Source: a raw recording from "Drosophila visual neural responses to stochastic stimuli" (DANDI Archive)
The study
The authors alter ion channel expression in single cell types of the fly motion-detection circuit and ask how the timing of excitatory and inhibitory inputs relates to the speed tuning of motion detection. T4 (light edges) and T5 (dark edges) are direction-selective; Tm3 is one of the excitatory inputs to T4.

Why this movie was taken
It is one of many recordings, apparently a genetic control going by its label (Tm3 driver, no manipulation). Two-photon imaging (930 nm) of the optic lobe of a living female Drosophila, with GCaMP6f in T4 and T5, brighter when calcium rises. Left: fluorescence, fixed contrast. Right: dF/F against each pixel's 25th percentile in this clip, -32.4% (black) to +586.8% (white). The clip runs 0 to 59.69 s in 195 frames, each averaging 4 raw frames, the first 780 of 12762; times assume 13 Hz (the series header says 3 Hz, taken as an error). The session used visual stimuli, but what was shown, and when, is not stored. Horizontal stripes or uniform flicker are probably stray stimulus light. Stored frames appear already motion-corrected, which can leave black margins and jumps; bleaching is uncorrected. Smoothed by 1 px, enlarged 2x; scale unknown; orientation may be rotated or mirrored.

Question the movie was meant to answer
Does calcium in T4 and T5 change during the clip, and if so where and when?

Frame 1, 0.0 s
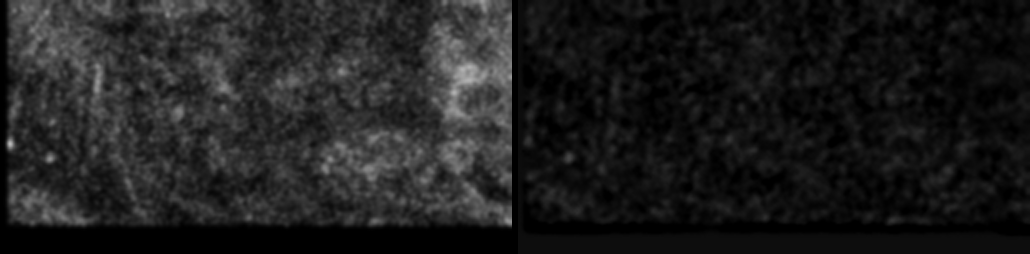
T4 and T5 neurons compute the direction of visual motion in the fly's optic lobe. From other work, T4 dendrites in the medulla compare signals from neighbouring points in the eye: Tm3 and Mi1 supply fast excitation for light edges, while other inputs add delayed or inhibitory signals. T5 does the same for dark edges in the lobula. Both send axons to four lobula plate layers, each tuned to one of four directions. Motion in the preferred direction depolarises the cell, opens voltage-gated calcium channels, and so brightens GCaMP6f. The wider study changes ion channels in single cell types to ask how input timing sets speed tuning; this fly, apparently carrying the Tm3 driver alone, would show the unmanipulated response.

At this moment the T4/T5 population is near its resting calcium. The neuropil glows dimly and unevenly, with a brighter patch at one edge and a few thin processes near the other, but dF/F is close to zero everywhere, with only fine speckle that is probably photon noise. Resting brightness therefore reflects mainly how much indicator and how many processes are packed there, rather than activity. The frame does not securely separate the lobula plate layers, or T4 from T5.

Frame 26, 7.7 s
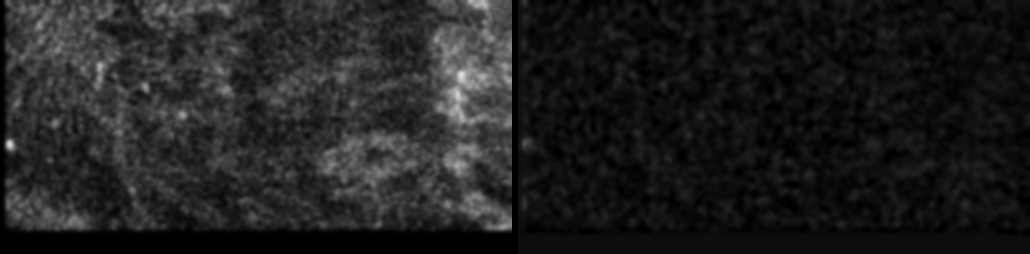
The T4 and T5 cells stay close to resting calcium for these 7.7 s, with no sustained or spreading rise: dF/F remains faint speckle across the neuropil. In other recordings these neurons are quiet without motion in their preferred direction. Their inputs, including inhibition, keep the membrane mostly below the range where calcium channels open, so a still or blank scene drives little calcium entry. That probably explains the quiet here, but motion too weak, or outside the part of the eye these cells serve, would look similar. The dF/F scale is also wide enough to hide modest responses.

The densely labelled neuropil at one edge changes its fine outline, and a dark gap within it fills and partly reopens, without a matching dF/F rise. Slight brain movement through the focal plane, plus photon noise, explains this better than activity. The small bright spot at the opposite edge comes and goes, so it is not a clear calcium event either.

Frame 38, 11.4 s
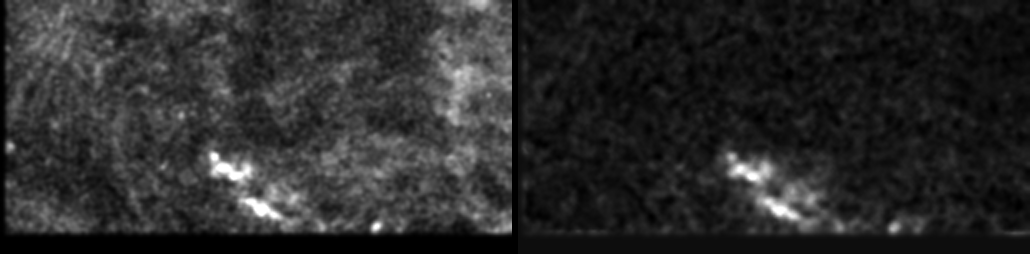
A small group of T4 or T5 processes has just taken in a large pulse of calcium, the first strong response in this clip. At 10.8 s this patch was still at baseline. At 11.1 s weaker beads light up along the lower margin, and by 11.4 s two neighbouring beaded clusters deeper in the field, lying along one oblique band, reach several-fold dF/F. The surrounding neuropil stays dim and in place, so calcium entry fits better than a focus shift. The background has also been climbing slowly since about 8.6 s, even in the dimmest tissue, as stray light from a brightening screen would. A light edge moving in the preferred direction is therefore a likely drive, its summed excitation opening voltage-gated calcium channels. Light edges mainly excite T4 and dark edges T5 [PMC7069908], but the label does not separate them. A single-layer response would look like such a band, though the layer is not identifiable.

Around 9.5 s a few thin parallel processes elsewhere brightened modestly, faded over the next second or two, and were still a little above rest at 11.1 s. They may be axons or neurites of other columns, activated separately and more weakly.

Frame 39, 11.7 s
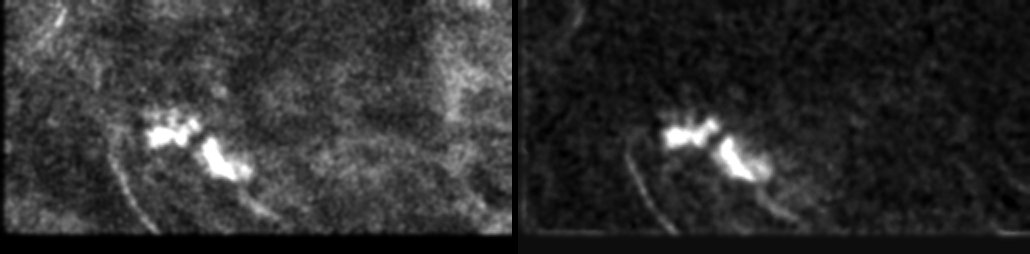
Calcium entry is passing along the band from one group of T4 or T5 processes to the next. The cluster that led at 11.4 s is still active and overlaps the trailing bright cluster now, while a new strong cluster has lit up further along. Where the other 11.4 s cluster sat, only a faint process remains. The rest of the neuropil stays in place, so this is probably successive cells responding rather than tissue shifting. These neurons map visual space in order, so an edge moving across neighbouring eye columns would activate them in turn. The drop within about 0.3 s suggests brief excitation and fast calcium clearance, though it is quick for GCaMP6f, and a slight focus change could contribute.

A thin curved process has also brightened, ending close to the new cluster, and another appears at the far upper edge. They are probably axons or neurites of active cells, with calcium entering along the fibre as well as in its branches, but no continuous link to the clusters is visible.

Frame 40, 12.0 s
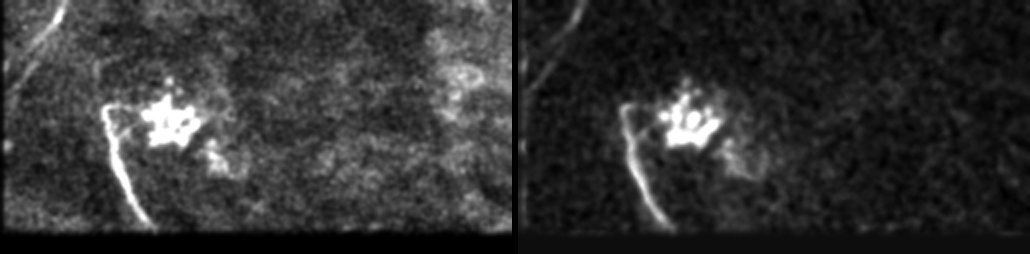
Calcium has left the trailing T4 or T5 cluster and become concentrated in the one ahead of it, so activity has moved another step along the band. The trailing cluster falls to a faint remnant within 0.3 s, while the leading one stays several-fold above baseline and fills short beaded branches on one side. This second rapid handover strengthens the case for neighbouring cells being driven in turn, probably by an edge crossing their eye columns. The drop is again fast for GCaMP6f, so a small focus change may add to it.

The curved fibre has brightened strongly and now shows a bend and a fine side twig reaching toward the active cluster. This nearly continuous link supports my guess that it is a neurite of an active cell, perhaps the one with the beaded arbor. Its calcium peaks after the arbor first lit, which could reflect later entry along the fibre or a second cell joining. The process at the far upper edge also lengthens and brightens, probably a separate cell.

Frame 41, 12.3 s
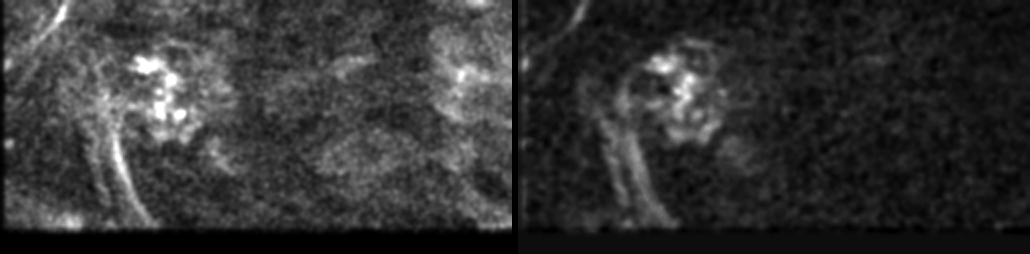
Calcium has fallen in the T4 or T5 arbor that dominated at 12.0 s, while a wider set of finer branches beyond it is now active. The arbor's densest part drops from several-fold dF/F to a weak outline within 0.3 s. A beaded chain and a small cluster now carry the strongest signal, farther from the trailing remnant, so activity continues in its earlier direction. An edge reaching the next eye columns could do this, recruiting cells whose terminals interleave with the first.

The curved fibre dims and loses its bend and side twig, and at least one parallel strand appears beside it, where no fibre was visible at rest. This suggests several neurites running as a bundle, joined one after another, and weakens my assignment of the single fibre to that arbor.

A patch at the lower margin, away from the band, also starts to brighten. The neuropil is displaced no more than it was at rest, so sliding does not explain these changes; a small change of depth remains possible and could sharpen the drop.

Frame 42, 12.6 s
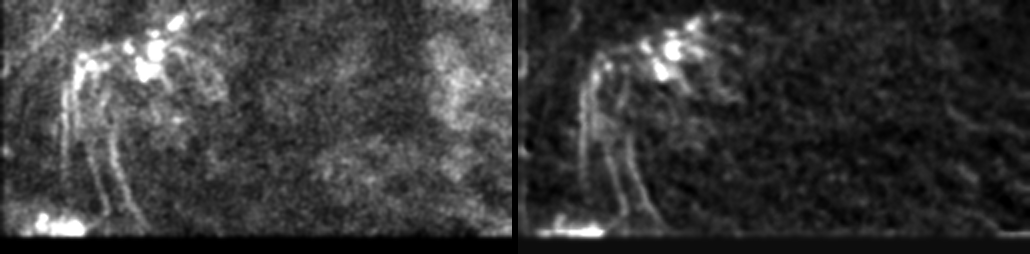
The active T4 or T5 cells still hold high calcium, which now shows clearly in both fibres and swellings. At least three thin fibres run side by side, and the outer ones bend at the top into a beaded process that nearly reaches two intensely bright swellings. This looks like axons turning into a terminal layer and ending in boutons, where calcium would drive transmitter release, and it supports the bundle reading.

The arc of beads seen at 12.3 s has almost vanished, which is abrupt for GCaMP6f decay alone. The tissue has slid a little at this moment, but only by about a twentieth of the distance the active zone has covered since 11.4 s. Sliding can therefore distort this step without producing the advance, which has run steadily one way along the band. Cells driven in turn by an edge remain the better explanation, with some change of depth possibly adding to the abruptness.

The patch beside the lower margin now holds intensely bright beads. It had begun to brighten before the tissue slid, so these are probably other active processes, though dF/F is exaggerated at that edge.

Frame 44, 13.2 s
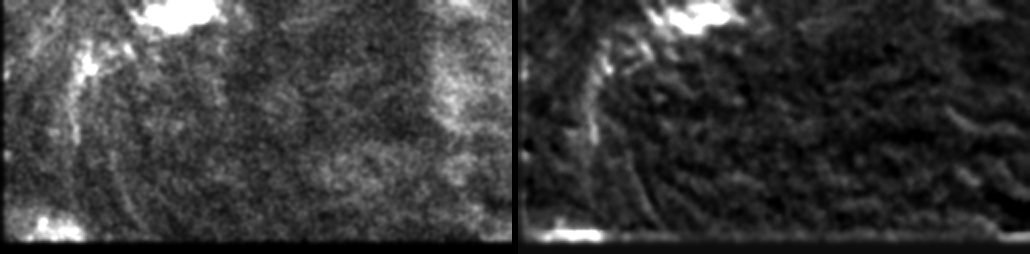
Calcium in the active T4 or T5 processes is now concentrated in a large, merged group of terminals further along the same band, at the upper edge of the field. This group appears by 12.9 s and is broader and saturated by 13.2 s, while the two swellings that led at 12.6 s shrink and then vanish. An edge reaching the next eye columns could recruit these cells together, and closely packed boutons would blur into one mass. The streaky, relief-like dF/F texture far from the response shows that the tissue is sliding, most strongly now. That slide is still less than a tenth of the distance the activity has travelled since 11.4 s, so it distorts the picture but does not make the sweep. The mass is cut off by the edge of the field, so its full extent is unknown.

The fibre bundle follows the same order: the innermost fibre peaked at 12.0 s, the outer part peaks in bright beads around 12.9 s and then dims. Axons serving successive columns, filled and cleared in turn, would look like this. The bright beads at the lower margin peak around 12.9 s, probably a brief response of other processes exaggerated by the movement.

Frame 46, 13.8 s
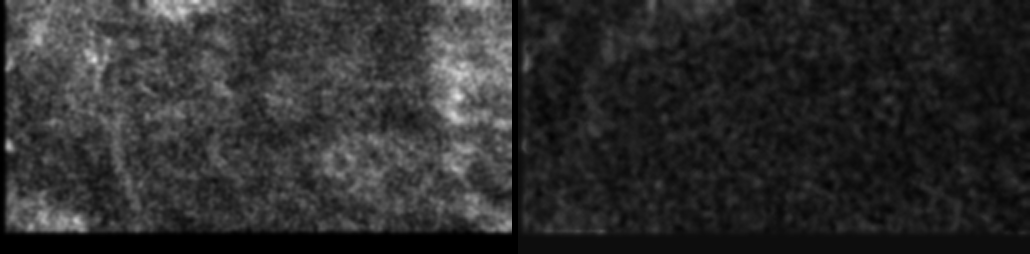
The T4 or T5 response has ended here, with the active cells back close to resting calcium. The large terminal group shrinks by 13.5 s and keeps only a trace of dF/F at 13.8 s; the beaded outer fibre fades over the same 0.6 s. The sweep has reached the edge of the field, so an edge carrying on past these cells would remove their excitation; closed calcium channels, pumping and buffering would then clear calcium, and GCaMP6f could follow much of this drop.

The tissue has also settled back, because the streaky, relief-like texture fades over the same two frames. Some of the fall may therefore be active terminals leaving the plane or the field, and this movie cannot fully separate the two.

One inner fibre stays visible at rest with almost no dF/F. Its paired bright and dark edges at 13.5 s are displacement, but its signal around 12.0 s was several times its resting brightness while the tissue was nearly still, so that was calcium. The patch at the lower margin dims too, staying slightly above its earlier level at 13.8 s, as a decaying response would.

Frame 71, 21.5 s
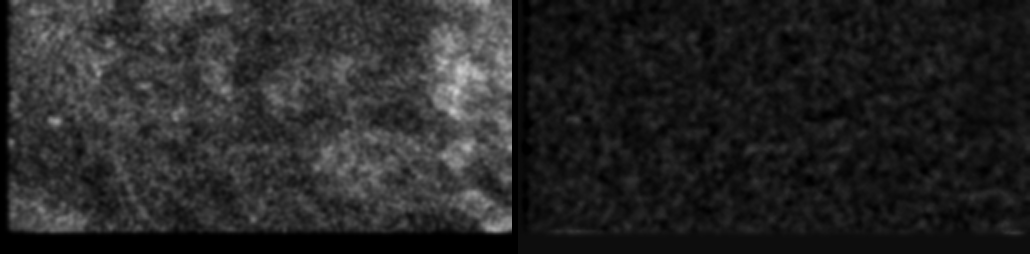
The T4 and T5 cells finish returning to rest and then stay quiet. The last traces of calcium, in the terminal group at the edge of the field and in beads near the top of the fibres, are gone by 15.1 s, and no local or spreading rise follows up to 21.5 s. The background, by contrast, stays raised until about 20.5 s and then starts to fall. Dim and densely labelled tissue are raised by the same amount, whereas calcium would brighten labelled processes most, so this is probably stray light from a screen that stays bright. If so, these cells rest under steady light much as they did in the darker period before the response, as expected of neurons that report motion rather than brightness. It also leaves no sign of lingering activity in the cells that responded.

One thin fibre remains visible throughout at near-zero dF/F, so it is a labelled process at rest that took part in the response. The patch at the lower margin returns to the resting glow it had before the response. A small spot among the processes near one margin brightens at 21.5 s, but it has appeared and faded before with little dF/F, so it is not clear calcium entry.

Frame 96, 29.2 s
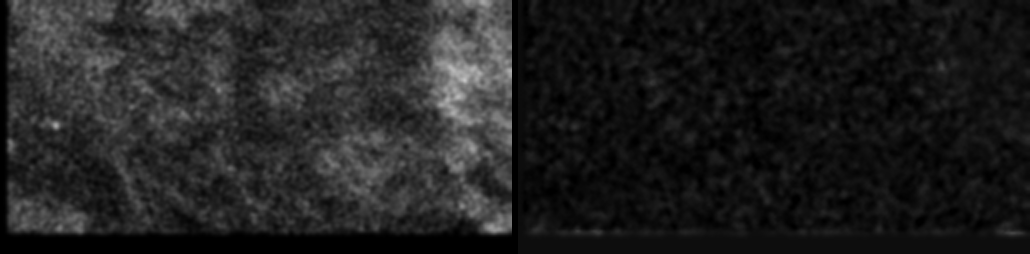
A second, weaker sweep of calcium passes through the T4 or T5 population, along the same band and in the same direction as the first, and the cells return to rest within about 3 s. At 22.8 s they are still quiet. Faint branches nearer the lower margin brighten at 23.1 to 23.4 s, then a finely branched patch at 23.7 s and a curved fibre with a beaded arbor at 24.0 s, probably an axon or neurite and its terminals. Compact swellings light up still further on at 24.3 to 24.9 s, and by 25.2 s activity reaches a group at the upper edge of the field. Nearly all of it is gone by 25.8 s.

The tissue hardly moves during this sweep, so different cells are being activated in turn, as an edge crossing successive eye columns would do. The background falls at the same time, from about 20.5 to 26 s, back to its level at the start. The screen is probably darkening, which suggests a dark edge travelling the same way as the earlier light edge. T5 responds to dark edges, and T4 and T5 cells with the same preferred direction end in the same lobula plate layer [PMC5582866]; that would explain why both sweeps share one band. The cell types are not labelled separately, so this is inference. The two sweeps start about 12 s apart.

From 26.5 s to 29.2 s the cells stay quiet in this darker state.

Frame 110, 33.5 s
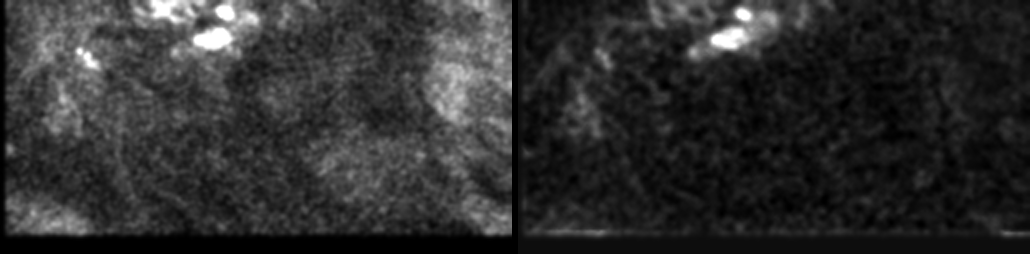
A third response begins in the T4 or T5 cells after more than 7 s of quiet. They stay at rest through 32.9 s; at 33.2 s calcium rises in swellings at the upper edge of the field, and by 33.5 s the strongest are several-fold above baseline. This time activity starts where the two earlier sweeps ended, and its centre lies beside that stretch of the band, toward the middle of the neuropil. A beaded cluster and a fainter, finely branched patch farther out brighten more weakly, and so does the patch at the lower margin. The swellings look like terminals where calcium would drive transmitter release. The grading could mean that some cells are excited more strongly, or that they are at different stages of rising or falling, as when an edge crosses their eye columns.

By 33.5 s the tissue is displaced no more than at rest, so movement explains little of this, although dF/F right at the lower margin stays unreliable.

The background has begun to climb again, from about 32.5 s, some 24 s after it first did. A light edge is probably entering again. Because it reaches this side of the field first, it may be coming from the opposite direction, which would excite the subtype with the opposite preference.

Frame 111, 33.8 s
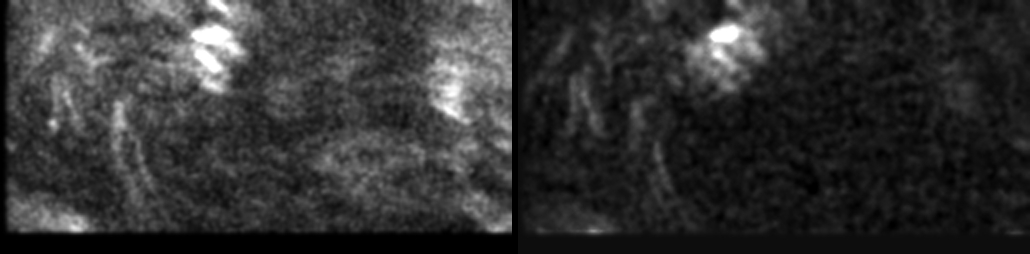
The active T4 or T5 terminals keep their high calcium while the signal spreads into neighbouring swellings deeper in the field. The main swelling at the upper edge stays several-fold above baseline in nearly the same place. Within 0.3 s an elongated swelling and a weaker patch appear next to it, where there was only dim neuropil. These could be further boutons of the same cells filling with calcium, or terminals of neighbouring cells recruited by a moving edge.

The cluster beside the main swelling and the small beaded cluster both fade abruptly, which is fast for GCaMP6f, so a small change of depth may contribute. A spot in the dense resting neuropil on the far side also brightens, raising that region by about a quarter. Its outline sharpens together with the brightening, so a focus change and a modest calcium rise cannot be told apart there.

Two side-by-side fibres emerge, and several short processes appear near them. One of the two is the fibre visible at rest, now slightly brighter. The other occupies tissue where no fibre showed at rest, so calcium is probably entering a second axon.

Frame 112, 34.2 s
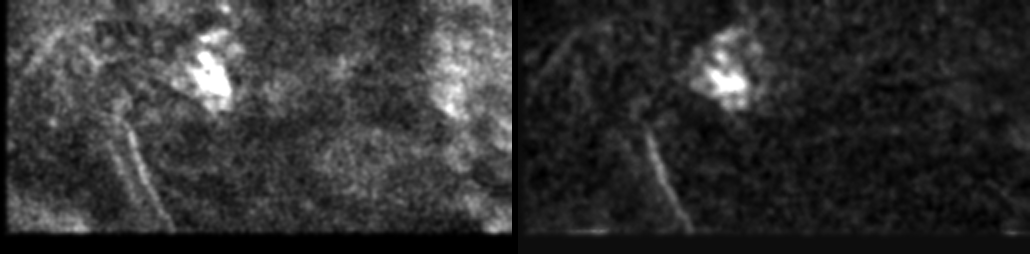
Calcium in the active T4 or T5 terminals is now highest one step deeper in the field. Within 0.3 s the swelling that led at the upper edge falls from several-fold dF/F to weak patches, while the elongated swelling beside it becomes a broad, saturated mass with small beads along its far side. If these are boutons of neighbouring cells, excitation may be passing from one set of eye columns to the next. The dense resting neuropil across the field stays in place, so the whole field has not slid sideways. The leading swelling's drop is fast for GCaMP6f, so a slight change of depth may add to it.

Of the two parallel fibres, the one that was invisible at rest is now the brighter, a straight line with clear dF/F, while its neighbour is only moderately above its resting brightness. The two stay the same distance apart as at 33.8 s, so this is probably calcium entering one axon more than the other rather than one fibre shifting onto darker background.

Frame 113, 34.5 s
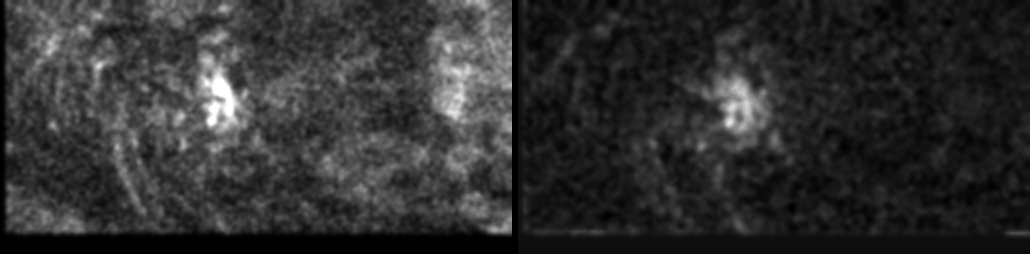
The active T4 or T5 terminals still hold raised calcium, but it is weaker and has moved another step deeper. The saturated mass gives way within 0.3 s to a looser cluster of beads and short branches around a dim centre, at intermediate dF/F, and the beads nearest the upper edge fade almost to rest. This is the third successive step the same way in this episode, as expected if an edge drives neighbouring eye columns in turn while calcium clears from the cells behind it. Faint beads beyond the cluster may be the next terminals starting to fill, but they are close to the noise.

The fibre that stood out at 34.2 s falls to less than a third of its excess brightness but remains in the same place, beside its still visible neighbour. That fits calcium clearing from one axon after a brief pulse, without needing displacement. The tissue has moved by much less than the terminals' advance, so a change of focus could alter the details of this step but not its direction.

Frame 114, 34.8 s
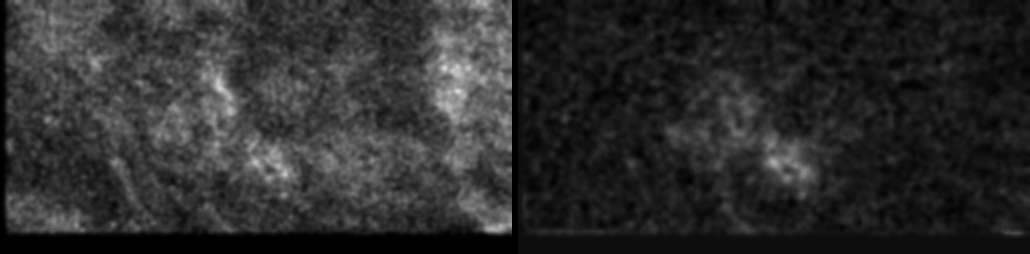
Calcium is falling in the T4 or T5 terminals that led at 34.5 s, while a separate group one step deeper in the field takes over. The older cluster drops to a weak haze but keeps its place and roughly its beaded outline around a dim centre. The new cluster, several beads at intermediate dF/F, occupies neuropil that was almost at rest, so one arbor sliding sideways cannot explain both. One faint bead I thought might be starting to fill at 34.5 s is now brighter at the near edge of this group, which supports real calcium entry there. This fourth step in the same direction fits an edge exciting neighbouring eye columns in turn.

The new group is weaker than the mass at 34.2 s, perhaps because its cells are less strongly driven or still filling. The dense resting neuropil looks broader and brighter with little dF/F, so a focus change may still exaggerate the handover. A short process in the older cluster stays bright, at nearly twice its resting level, so it probably still holds residual calcium.

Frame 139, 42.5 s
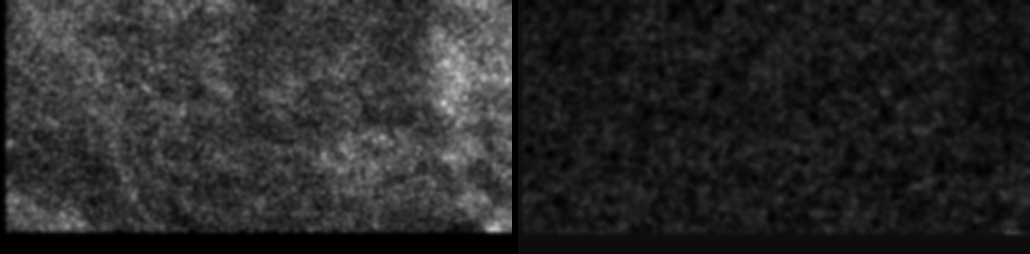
The third response takes one or two more steps and ends, and the T4 and T5 cells return to rest. At 35.1 s the group that took over at 34.8 s is still active and beads closer to the lower margin have joined it; at 35.4 s only a faint trace near that margin remains, and by 35.7 s all are at baseline. The sweep has thus crossed the field from the upper edge to the lower margin in about 2 s, opposite to the first two, which fits an edge moving the opposite way. An edge that had left these cells' part of the eye would remove their excitation; calcium channels would then close and pumps and buffers clear the calcium. The decay within about 1 s is plausible for GCaMP6f, so no focus change is needed to explain it. All three episodes lasted roughly 2 to 3 s.

The cells then stay quiet through 42.5 s although the background remains raised evenly over dim and dense tissue, probably stray light from a bright screen. Steady light again leaves them at rest.

A thin fibre and a small branched process recur at near-zero dF/F, so they are labelled processes at rest, sharpening and blurring with slight focus drift. The short bright process in the older cluster fades to its resting level by 35.4 s, as residual calcium would.

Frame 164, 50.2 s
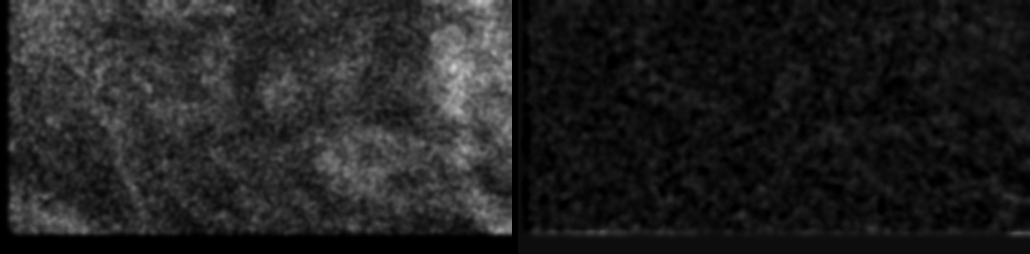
A fourth, weaker response sweeps through the T4 or T5 cells, along the same band and in the same direction as the third. They are quiet at 44.9 s. Calcium rises in swellings at the upper edge of the field at 45.2 to 45.5 s, moves into a patch of fine branches at 46.2 to 46.5 s, then into an oblique process at 46.8 s and a string of beads near the lower margin at 47.1 s, where dF/F is strongest. One bright bead is left at 47.4 s, and all are near baseline by 47.7 s. The tissue stays nearly in place for most of the sweep, so neighbouring cells are being driven in turn. A short strand near the thin resting fibre brightens at 45.8 s and fades within a second, probably a neurite of another active cell.

Most of this response is weaker than the third. The background falls from about 44 to 49 s, so the screen is probably darkening again behind a dark edge that travels the way the light edge of the third response did. T5 cells sharing a layer with the T4 cells of that response would account for the shared band, though the cell types are not separated here.

Onsets are now about 12, 10 and 12 s apart. Each pair, a light and then a dark edge, is 12 s apart, as in a fixed stimulus cycle. The cells stay at rest to 50.2 s in the darker state.

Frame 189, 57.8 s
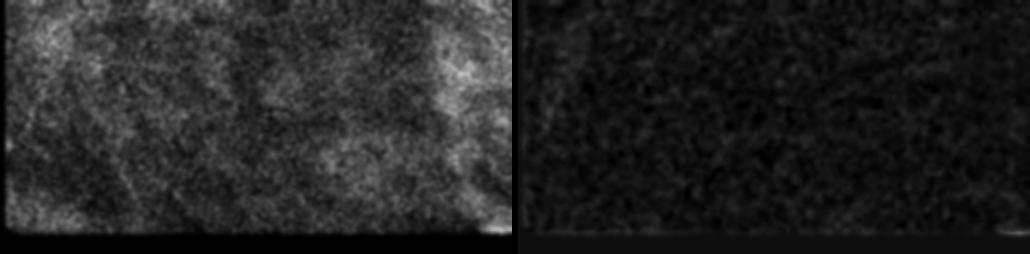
The T4 and T5 cells stay near resting calcium for most of these 7.6 s. dF/F remains speckle from 50.2 to 56.6 s, with none of the bright arbors or terminals of the earlier episodes. Those episodes lasted about 2 to 3 s, so a comparable one would have shown, although a very brief or weak response could be missed. The cells are probably again without effective preferred-direction motion, and the fourth response left no lingering calcium.

From 57.2 s faint parallel strands and a diffuse patch brighten slightly in the neuropil beyond the thin resting fibre, and they stay above rest at 57.8 s. The background has begun to climb too, from about 56.5 s, probably as the screen brightens again, but the strands gain more than it does. Strands in this same neuropil brightened at 9.5 s, about as long after the first climb in background, so weak calcium entry into a few axons or neurites is the likelier reading, although the signal is close to the speckle.

The dense neuropil keeps changing its fine outline without a lasting dF/F rise, and the thin fibre sharpens and blurs, as expected from slight focus drift.

